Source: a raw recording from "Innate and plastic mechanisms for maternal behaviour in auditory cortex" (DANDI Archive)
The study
Mouse pups away from the nest emit ultrasonic distress calls, and virgin females can learn to retrieve them while co-housed with a mother and litter. The authors imaged excitatory or inhibitory neurons in the auditory cortex of female mice during tones, pup calls and altered calls, and asked how much sensitivity to calls is innate and how experience and oxytocin shape it.

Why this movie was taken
It is one of many recordings made before and during co-housing. This C57BL/6 virgin, tested every 12 h, had just begun to retrieve. Pup calls morphed in tempo (changed interval between syllables) were played; sound times are not stored. One grey panel shows in vivo two-photon imaging of a calcium indicator (type not recorded) in inhibitory neurons; a cell brightens as calcium rises with firing. The clip covers 58.62 s, 230 frames about 0.26 s apart, from raw frames 584-817 of 2020. A 5-frame (1.3 s) running mean and slight smoothing blur fast changes; fine flicker is photon noise. Motion and bleaching are uncorrected, contrast is fixed, scale is unknown, and the view may be rotated or mirrored. The excerpt was not chosen for its content and may be uneventful.

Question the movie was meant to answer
Do inhibitory neurons change their calcium signal while tempo-morphed pup calls are played at this stage, and if so which cells and how?

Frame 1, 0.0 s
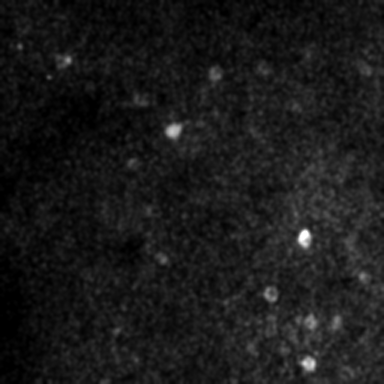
These are inhibitory interneurons in the auditory cortex of a virgin female who has just begun retrieving pups. They are a sparse minority among excitatory cells that carry no label here, which fits the few scattered somata in mostly dim neuropil. In auditory cortex generally, interneurons are driven by thalamic and local excitatory input and release GABA onto pyramidal cells, sharpening the timing and selectivity of sound responses. Spikes open voltage-gated calcium channels, and the indicator reports the resulting rise, which outlasts the spikes themselves. Morphing the interval between syllables asks whether these cells care about call tempo, which retrieval experience may be retuning.

At this moment the population is unevenly lit. One oval soma is by far the brightest, two others are strong, and the rest are faint. A nearby cell shows a ring with a dim centre, as expected when indicator fills the cytoplasm but stays out of the nucleus, a common sign of a healthy cell. The brightest somata look more filled, which could mean high calcium, but also heavy expression, indicator in the nucleus or a different optical section. One frame cannot separate firing from these, so each cell's later changes against its own baseline will be the test.

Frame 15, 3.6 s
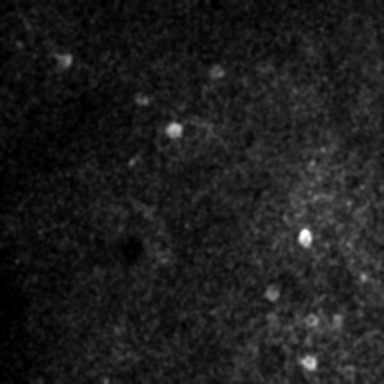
The fine dendrites and axons of the labelled interneurons begin to gain calcium signal at the end of these 3.6 s. From about 3 s a mesh of processes above the brightest cell and a curved neurite beside the strong upper soma emerge together, while that soma keeps its outline. A new plane would be expected to trade some structures for others. Here processes appear and no cell body is lost, so calcium entry during synaptic drive or spiking fits better. A small axial shift remains possible, because it alters the signal of small structures most readily (PMC7318612).

No soma shows a clear transient. The brightest interneuron loses about a quarter of its signal by 1 s and recovers by 3.6 s; that could be a fall and rise in calcium, or slight settling of the tissue, which slides by a small fraction of a cell width. The ring-shaped soma and the cell below it look more or less filled from moment to moment, but photon noise in such dim cells is nearly as large as those differences, so they do not reveal a change of plane. With sound times missing, nothing here can yet be assigned to a call.

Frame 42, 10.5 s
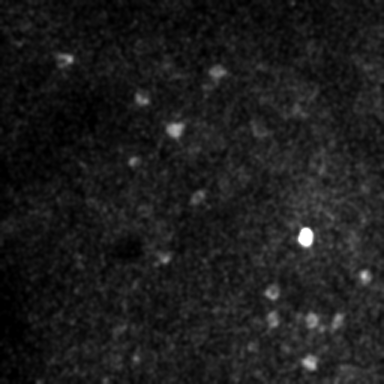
The neuropil of these interneurons completes a brief calcium event, and several somata then brighten together. The mesh above the brightest cell and the curved neurite peak near 4.3 s and have largely faded by 5 s. The lowest bright soma rises by about a quarter with them, while the strong upper soma and the ring cell do not. A gain in processes without loss of cell bodies suits synaptic drive or spiking better than a new plane.

From about 8 s a second, wider activation begins. The brightest interneuron nearly doubles between 7.2 and 9.2 s and reaches the display limit, which hides its peak. An upper soma and the lowest bright soma peak near 9 s, the soma beside the dark gap a little later, the small elongated soma between 9 and 10 s, and a faint soma near the ring cell at about 10.3 s; other faint cells also emerge. Their peaks are staggered and the ring cell changes little, so shared input or a change in brain state probably recruited part of this population. The tissue slid slightly just beforehand, by less than a tenth of a cell width, so the animal may have moved and focus could contribute.

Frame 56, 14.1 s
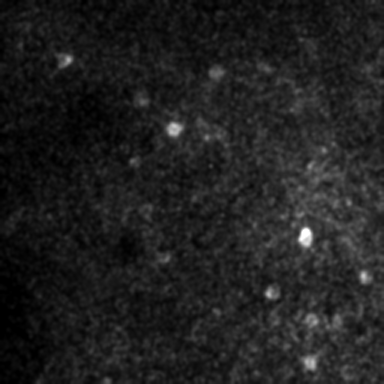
One interneuron, the small soma near the field's edge, below and to the side of the brightest cell, fires what is probably a burst. Its signal climbs from about 9.5 s, peaks near 12 s at roughly four times its resting level, and has lost half of that rise by about 13.4 s. At 14.1 s it is still about twice its starting level. The cell keeps a compact, filled outline throughout and its neighbours hold their places, so spiking followed by calcium clearance fits far better than passage through focus.

The cell does not act alone. The brightest interneuron stays at the display limit until about 12 s and then falls by roughly a quarter. The soma just above the lowest bright one, an upper soma and two fainter cells are also raised between 10.5 and 13 s and then decline. The lowest bright interneuron does the opposite, falling to about half of its 9 s peak, which suits clearance of its earlier calcium or inhibition by its neighbours. The shared activation is therefore ending cell by cell.

By 14.1 s the curved neurite and the mesh are lighting up again, as they did about 10 s before.

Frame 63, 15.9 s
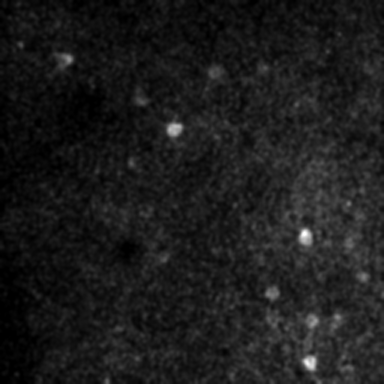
The interneurons' neuropil goes through its second brief calcium event, about 10 s after the first. The mesh above the brightest cell and the curved neurite beside the strong upper soma peak near 14.6 s, when the signal in the mesh is about half above its resting level, and fall by half within 0.8 s. The same processes light up as before and the strong upper soma keeps its position and shape, so a volley of synaptic and axonal activity explains the event better than a shift in depth. The regular spacing is suggestive, but two events cannot establish a rhythm.

The somata follow their own courses. The edge cell finishes its decay and is at its resting level by 15.4 s. The brightest interneuron falls by about a third, probably as calcium from the earlier shared activation is cleared. The lowest bright soma rises from about 15 s, later than the neuropil around it, and is still climbing at 15.9 s. That lag suits continued spiking after the neuropil volley, or an unrelated burst.

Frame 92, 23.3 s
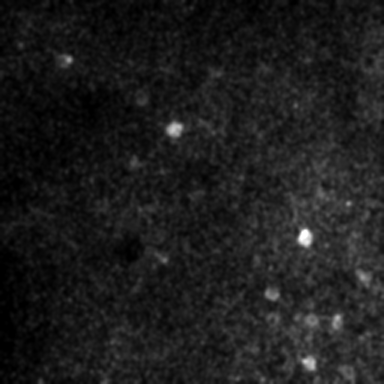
The lowest bright interneuron completes a probable calcium transient. It reaches about 60% above its 14 s level by 16.4 s, holds that to about 17.2 s and has fallen back most of the way by 18.4 s. The neuropil stays quiet while it decays and the tissue hardly moves, so clearance after a run of spikes is the simplest reading.

From 20 to 23.3 s a few cells become active again. The brightest interneuron climbs by about 80% from its lowest point near 20 s, the small elongated soma rises from about 22 s, and the edge cell roughly doubles from a dim start. The ring cell and the strong upper soma show no matching rise, so this is not a general brightening, and some shared excitatory drive onto a subset is possible. The climb is already under way before the mesh of processes begins to brighten at about 23.3 s, so these cells did not simply follow the neuropil. Differences in how hollow or filled the dim somata look are no greater than photon noise would give.

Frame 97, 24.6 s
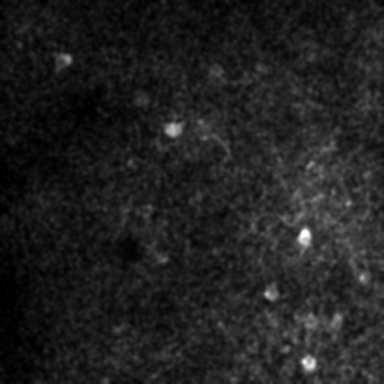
The interneurons' neuropil lights up for a third time, again about 10 s after the last event. The curved neurite beside the strong upper soma and the mesh above the brightest cell gain signal from about 23.5 s, and the mesh is about 40% above rest by 24.6 s. Events near 4.3, 14.6 and now 24.6 s are too evenly spaced to look like chance fidgeting. The likeliest cause is that sounds were played on a fixed cycle of about 10 s, although no sound record confirms it. A movement triggered by each sound could add to the signal; in other mice, tones elicit whisker and body twitches (PMC13326863).

The lowest bright interneuron rises with the neuropil, by roughly a third, which makes it the best candidate for a soma driven by that cycle. The small elongated soma, the edge cell and the brightest cell had risen earlier and are already declining, so the neuropil event does not recruit every interneuron. A short process, probably a proximal dendrite, also becomes visible beneath the brightest soma, as it would if dendrites were loading with calcium.

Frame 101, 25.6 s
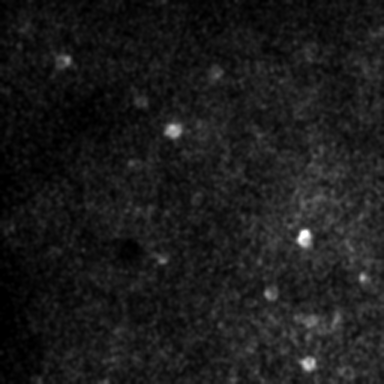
The calcium event in the interneurons' fine processes ends. The curved neurite and the mesh above the brightest cell hold to about 25 s, then fade together and are nearly gone by 25.6 s. The whole event lasted about 1.8 s at half height, and the running mean has stretched it, so the underlying volley was probably under a second or two. Calcium leaves thin processes quickly because they have a large surface for their volume, which suits this rapid fall.

The lowest bright soma peaks with the neuropil near 24.8 s and has lost about half of its rise by 25.6 s. The small elongated soma is back at rest by 25.1 s. The brightest interneuron is instead a little stronger than at 24.6 s, and the strong upper soma, the ring cell and the upper somata stay in place with no consistent change. Decay of some structures with no loss or gain of others is what calcium clearance predicts, and it gives no sign that the tissue was moving back to an earlier depth.

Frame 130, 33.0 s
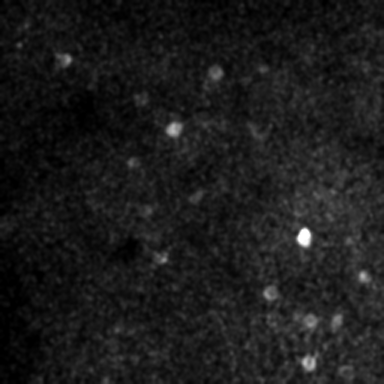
A subset of interneurons becomes active together midway between two neuropil events. The brightest interneuron falls by about 40% to 28.7 s, then more than doubles by 33.0 s, reaching the display limit. Around 30-31 s the small elongated soma roughly doubles and falls back within 1.5 s, the soma beside the dark gap triples and decays more slowly, and an upper soma and a faint cell near the ring cell rise briefly. The edge cell climbs gradually. These different rise and decay times, with the ring cell little changed, suit separate spike trains under some shared drive better than a single change of depth.

Tissue movement may contribute. The field is displaced sideways by about a tenth of a cell width at 27-29 s and slides back by 30 s, just as several cells brighten, so part of the recovery could be refocusing, or the animal may have moved and raised its arousal. The processes that lit up near 4.3, 14.6 and 24.6 s brighten only slightly here. If sounds do follow a 10 s cycle, this activity falls between them and is probably not a response to one.

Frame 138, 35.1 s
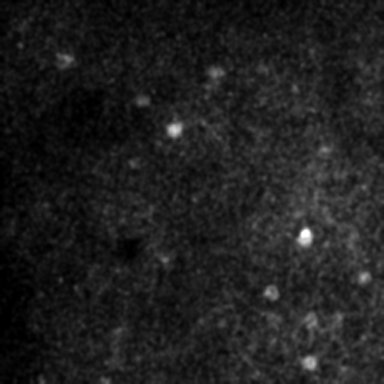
The edge interneuron shows a second, smaller candidate transient, and the brightest cell loses signal quickly. The edge cell peaks near 34.3 s, about 60% above its level at 31-32 s, and falls by about a third by 35.1 s while remaining compact, as in its larger transient at 12 s. The brightest interneuron peaks near 33.9 s and drops by about a quarter by 35.1 s. The two cells rose and fell together at 8-14 s as well, so they may share an excitatory input, though the tissue also slides by about a tenth of a cell width after 34 s and could sharpen the fall.

A fourth neuropil event would be due here if the 10 s cycle held. The mesh and the curved neurite do begin to brighten near 34.8 s, but weakly, and the lowest bright soma does not rise. A weaker volley could reflect a less effective sound, adaptation, or a change in the animal's state; none of these can be separated without the stimulus record. The strong upper soma shows no marked change.

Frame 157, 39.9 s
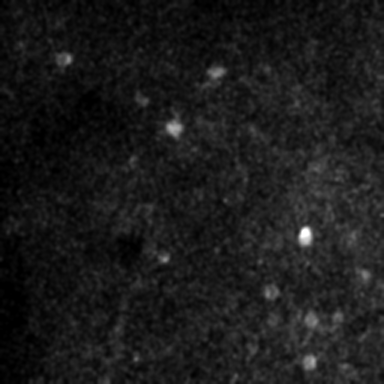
The interneurons' neuropil completes its weakest brief event so far, and individual somata then change one at a time. The mesh above the brightest cell peaks near 35.6 s, about a quarter above rest, and has fallen by half by 36.4 s. That keeps roughly to the 10 s spacing of the earlier events, which strengthens the case for a repeating stimulus, even though the lowest bright soma stays silent this time.

Afterwards one upper soma rises to a peak near 37 s and fades, while another climbs from about 37.5 s and stays raised at 38.5-39.7 s. The soma beside the dark gap rises gently, and the brightest interneuron fluctuates by about 15% around a steady level. The strong upper soma and the ring cell hold their signal and shape, and the field shifts by less than a tenth of a cell width. Sequential rises in single cells against steady neighbours suit independent spiking better than drift through focus, although a local tilt of the tissue cannot be excluded. None of these rises is timed to the neuropil event.

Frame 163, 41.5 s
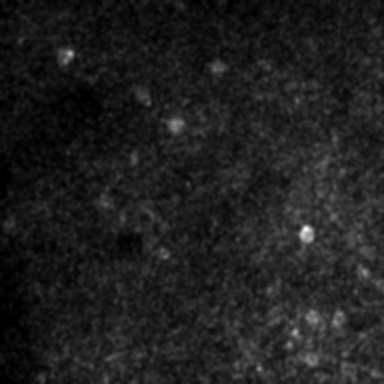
The tissue is displaced here, and this is the clearest real movement so far. The field slides by about a quarter of a cell width between 40 and 41.5 s, and many somata lose signal at once. The strong upper soma falls by about a third, the brightest interneuron by a similar share, and the ring cell, the lowest bright soma and an upper soma by roughly half. A fall in calcium in so many cells during a sideways slide is unlikely; their bodies have more probably moved partly out of the imaging plane. The brightest cell's lower half opens into a rim around a dimmer area, perhaps its nucleus.

Other structures come into view at the same time. Two small spots near the lowest bright soma, probably dendrites cut across, emerge from about 41 s and the surrounding neuropil strengthens. This exchange of cell bodies for processes is what a change of plane should look like, and the earlier neuropil events showed no such loss of somata. The small elongated soma stays near its usual level. The cause may be a body movement, which is a guess.

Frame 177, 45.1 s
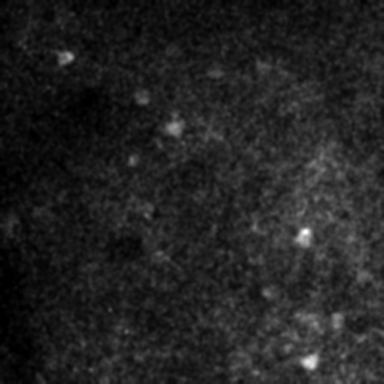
The lowest bright interneuron recovers from the displacement and then begins a separate rise. Its signal doubles between 41.5 and 43.8 s while the tissue slides halfway back, which only restores its usual level, so this first climb is mainly refocusing. It then holds steady to about 44.5 s. From there it rises again, about a third above that plateau by 45.1 s, while the residual displacement changes little. The brightest cell and the strong upper soma show no comparable jump, so this second step is a better candidate for spiking.

The neuropil starts to brighten at the same moment. The mesh above the brightest cell, the curved neurite and the spots near the lowest soma strengthen from about 44.8 s, as another event on the 10 s spacing would predict. A thin process also lights up beside the brightest soma, probably a dendrite. Joint onset in the processes and in this one soma fits a shared drive, probably sound, although movement may not have fully settled: upper somata and the ring cell remain fainter than before the slide.

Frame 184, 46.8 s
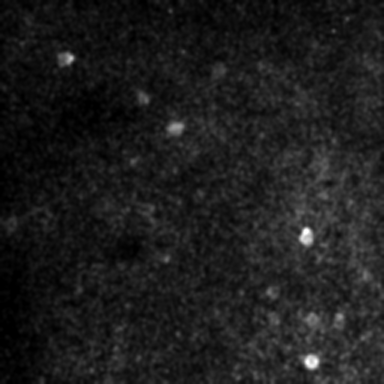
The lowest bright interneuron shows a strong calcium transient alongside the neuropil. The mesh above the brightest cell and the curved neurite peak near 45.8 s and have faded by about half at 46.8 s. The soma peaks slightly later, near 46.2 s, at nearly twice its 44 s plateau, and is still well raised as it declines at 46.8 s. The slower course in the soma suits clearance from a large cytoplasmic volume after a run of spikes, compared with thin processes that empty quickly.

Other interneurons show no comparable response. The strong upper soma holds its level, the ring cell and an upper soma stay faint after the earlier slide, and the brightest cell gains little. The tissue keeps a small steady offset through these 1.7 s, so a new displacement does not explain the rise. The event keeps to the 10 s spacing of those near 4.3, 14.6, 24.8 and 35.6 s. The lowest bright cell has taken part in some of these and not in others, so if sounds set the rhythm, its responses are unequal across them.

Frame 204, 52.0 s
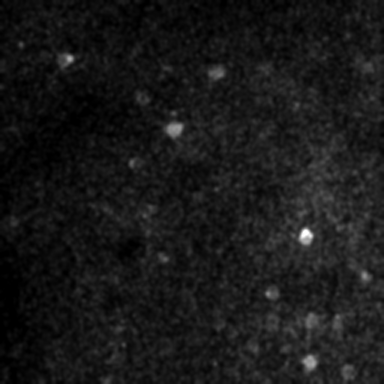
Several interneurons become active together between neuropil events, led by the small elongated soma and the edge cell. The small elongated soma nearly doubles by 47.9 s and is back down by 49 s. The edge cell, which showed the large transient at 12 s, triples by 49.1 s, has lost half of that rise by about 51 s and is near rest by 52 s. It is compact while bright, and this repeat of the same rise and decay in the same cell makes real bursts of spikes likely.

A faint soma near the ring cell, an upper soma and the brightest interneuron also rise between 47 and 49 s, so there is shared recruitment, with staggered peaks much like the activation at 8-13 s. The last part of the tissue slide is undone by about 48.5 s, which probably restores some of the upper soma's signal, but would not produce the edge cell's rise and fall. The lowest bright soma loses its earlier calcium by 48.4 s, rises modestly again to about 50 s and is back at rest by 52 s. This activity falls between the 10 s events and is probably linked to brain state or movement more than to a sound.

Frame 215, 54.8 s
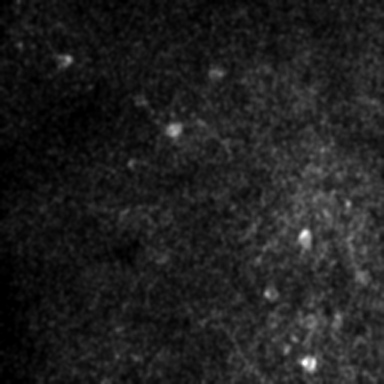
The interneurons' neuropil begins another event, right on the 10 s spacing. Between 54.3 and 54.8 s the curved neurite beside the strong upper soma and the mesh above the brightest cell light up together, and two spots near the lowest bright soma, probably its neighbours' dendrites or its own, appear with them. The strong upper soma and the ring cell keep their signal and place, and the tissue does not slide as it did at 41 s. Calcium entering many fine processes at once therefore explains the step better than a change of depth. Onsets near 3.3, 13.8, 23.6, 34.8, 45.0 and now 54.8 s make a repeating sound the likely trigger.

The lowest bright soma, steady until 54.3 s, rises by about half in the same half second, as it did at 45 s. The brightest interneuron had been declining since 52 s, by about 30%, and does not join in. The edge cell stays near rest. So the volley recruits processes widely, but few of the visible cell bodies.

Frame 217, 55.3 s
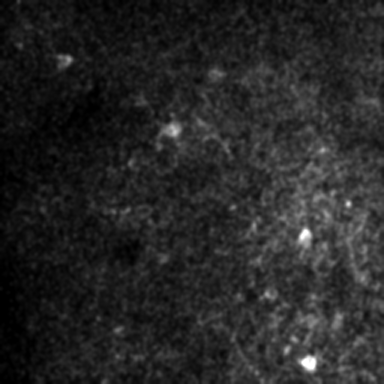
Calcium keeps building in the interneurons' neuropil and in the lowest bright soma. The mesh above the brightest cell, the curved neurite and processes leading to the edge cell brighten further, making this the strongest neuropil event of the recording so far. A process, probably a dendrite, also emerges from the strong upper soma, whose body stays where it was and changes little.

The lowest bright interneuron reaches about twice its 54 s level by 55.3 s, and part of it is at the display limit, which hides detail. The ring cell does not fade measurably and the small spots near the lowest soma strengthen, so nothing indicates the loss of somata that came with the real slide at 41.5 s. The brightest cell gains a little at its top. Processes and one soma rising together fit a strong synaptic volley that drives this interneuron to spike. The running mean spreads the onset over about a second, so the pace seen here is slower than the underlying response.

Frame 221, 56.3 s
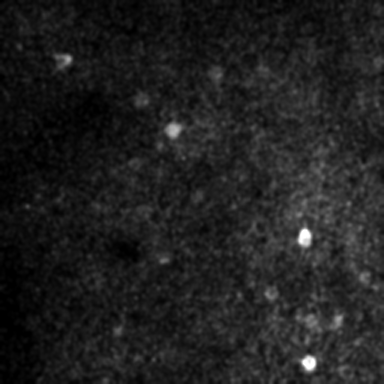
The neuropil event peaks and collapses, while the interneuron that responded with it stays loaded for longer. The mesh and the curved neurite peak near 55.6 s, when the mesh is about twice its resting signal, and have lost half of that by 56.1 s. The event thus lasted little more than a second, like the earlier ones, and thin processes again clear first. The lowest bright soma peaks near 55.8 s and is only slightly lower at 56.3 s, as expected if its larger cytoplasm clears calcium more slowly after a run of spikes.

The brightest interneuron rises by nearly half between 55.3 and 56.3 s as the processes around it fade. A delayed burst or release from inhibition could do this, as could uneven haze around it during the event; it did not rise in this way after every earlier event, so I would not call it a response. The small elongated soma also peaks modestly near 56.1 s. The strong upper soma and the ring cell stay in place without marked change.

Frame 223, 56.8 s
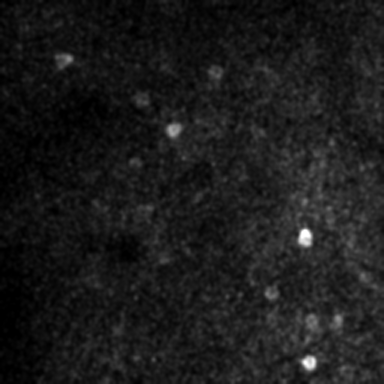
The interneurons' fine processes are returning to rest, and the lowest bright soma now clears calcium too. The diffuse signal around the brightest cell falls over this half second, completing the decay of the event that peaked near 55.6 s. Lower calcium in many dendrites and axons accounts for this, since the somata hold their positions and no group of cells is lost with the haze.

The lowest bright interneuron drops by about 17% between 56.3 and 56.8 s, its first clear decline since the peak, and remains well above its level before the event. The brightest cell stays strong while the haze falls, so background does not account for its signal. Small changes in how ring-like the dim somata look are within photon noise over so short a time and say nothing reliable about depth or firing.

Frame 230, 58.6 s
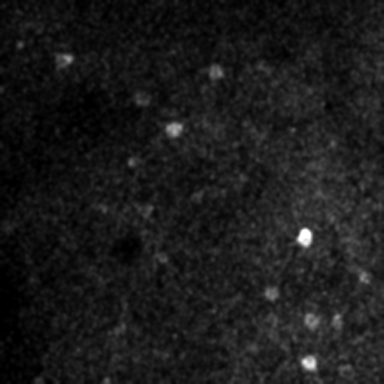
The lowest bright interneuron continues to clear calcium after the last neuropil event. From its peak near 55.8 s it falls to about two thirds by 57.9 s, then levels off or recovers slightly, staying about half above its level before the event. A decay over about 2 s with a lingering plateau suits a run of spikes followed by some continued firing. The neuropil is back at rest, so the soma's signal outlasts the volley.

Other cells act separately. The brightest interneuron strengthens by about 10% towards the display limit, the soma just above the lowest bright one brightens near 58 s, and the edge cell rises from a low point at about 57 s, though only weakly. These could be the start of another shared activation like those at 8 and 48 s, but the recording ends. No displacement of the tissue accompanies them.

Across the clip, brief neuropil events about 10 s apart, joined most strongly by the lowest bright interneuron, are the best evidence for sound responses. Which tempo each event followed cannot be told.

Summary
Cortical interneurons turn thalamic and local excitatory input into GABA release that shapes when, and how selectively, pyramidal cells answer sound. Their spikes admit calcium, which the indicator reports. Two kinds of activity stand out here. First, their dendrites and axons brighten briefly and together, peaking near 4.3, 14.6, 24.8, 35.6, 45.8 and 55.6 s, by about a quarter to twofold. These events last 1.5-2 s at half height, return about every 10 s, and involve the same processes while cell bodies keep their places. The lowest bright interneuron rises with most of them.

Second, between these events subsets of somata become active together, at 8-13, 30-34 and 47-51 s. The brightest cell and the edge cell take part each time; the edge cell rises about fourfold at 12 s and threefold at 49 s, with smooth decays over 2-3 s.

Real displacement is clearest at 40-44 s, when the field slides by about a quarter of a cell width and many somata dim at once. Smaller slides occur near 7-8, 27-29 and 34-35 s. Fine changes in how ring-like dim cells look are mostly photon noise.

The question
Probably yes for the neuropil and for one cell, but not for tempo. The sound record is missing, yet the 10 s spacing (40 frames) is too regular for chance. In a recording of the same field during pitch-shifted calls, the same processes brighten on the same 40-frame cycle, and the lowest bright interneuron rises there too. Recordings from two other mice lack a clear cycle, so the microscope alone is an unlikely source. A fixed sound schedule is therefore the likeliest cause, which is an inference. In visual cortex too, neuropil responds to stimuli more reliably than nearby somata (PMC5519560).

The lowest bright interneuron rises with the events near 4, 25, 45 and 55 s, most strongly in the last two, late after the second and not with the fourth. Its climb at 41.5-43.8 s is recovery from displacement. The brightest cell, the edge cell and the small elongated soma change strongly but without a fixed relation to the cycle, so their activity is probably spontaneous or linked to state. The strong upper soma and the ring cell show no consistent response. Event sizes differ, but the order of tempos is unknown, and one session cannot show change with experience.

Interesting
1. Interneuron neuropil answers almost every cycle, while few somata do. The processes may belong to cells outside the plane, or carry local input that does not reach spike threshold in these somata. I am confident of the contrast and unsure of its cause. Volumetric imaging, or indicator confined to somata, would tell.

2. Each sound may also make the mouse twitch. In other mice, tones elicit whisker and body movements (PMC13326863), and small movements can account for sound-evoked activity in visual cortex (PMC9905016). The events show gains of signal almost without losses, which argues against a pure focus artefact, but movement could still drive the calcium. A body camera and a calcium-insensitive second marker would separate these.

3. Groups of interneurons fire together between the cycles, with the edge cell and the brightest cell often joint members. They could share a subtype and respond to arousal, or share local input; part of each rise could be refocusing. Pupil tracking, with later staining for parvalbumin, somatostatin and VIP, would test this. Confidence is moderate for the edge cell's bursts and low for their cause.

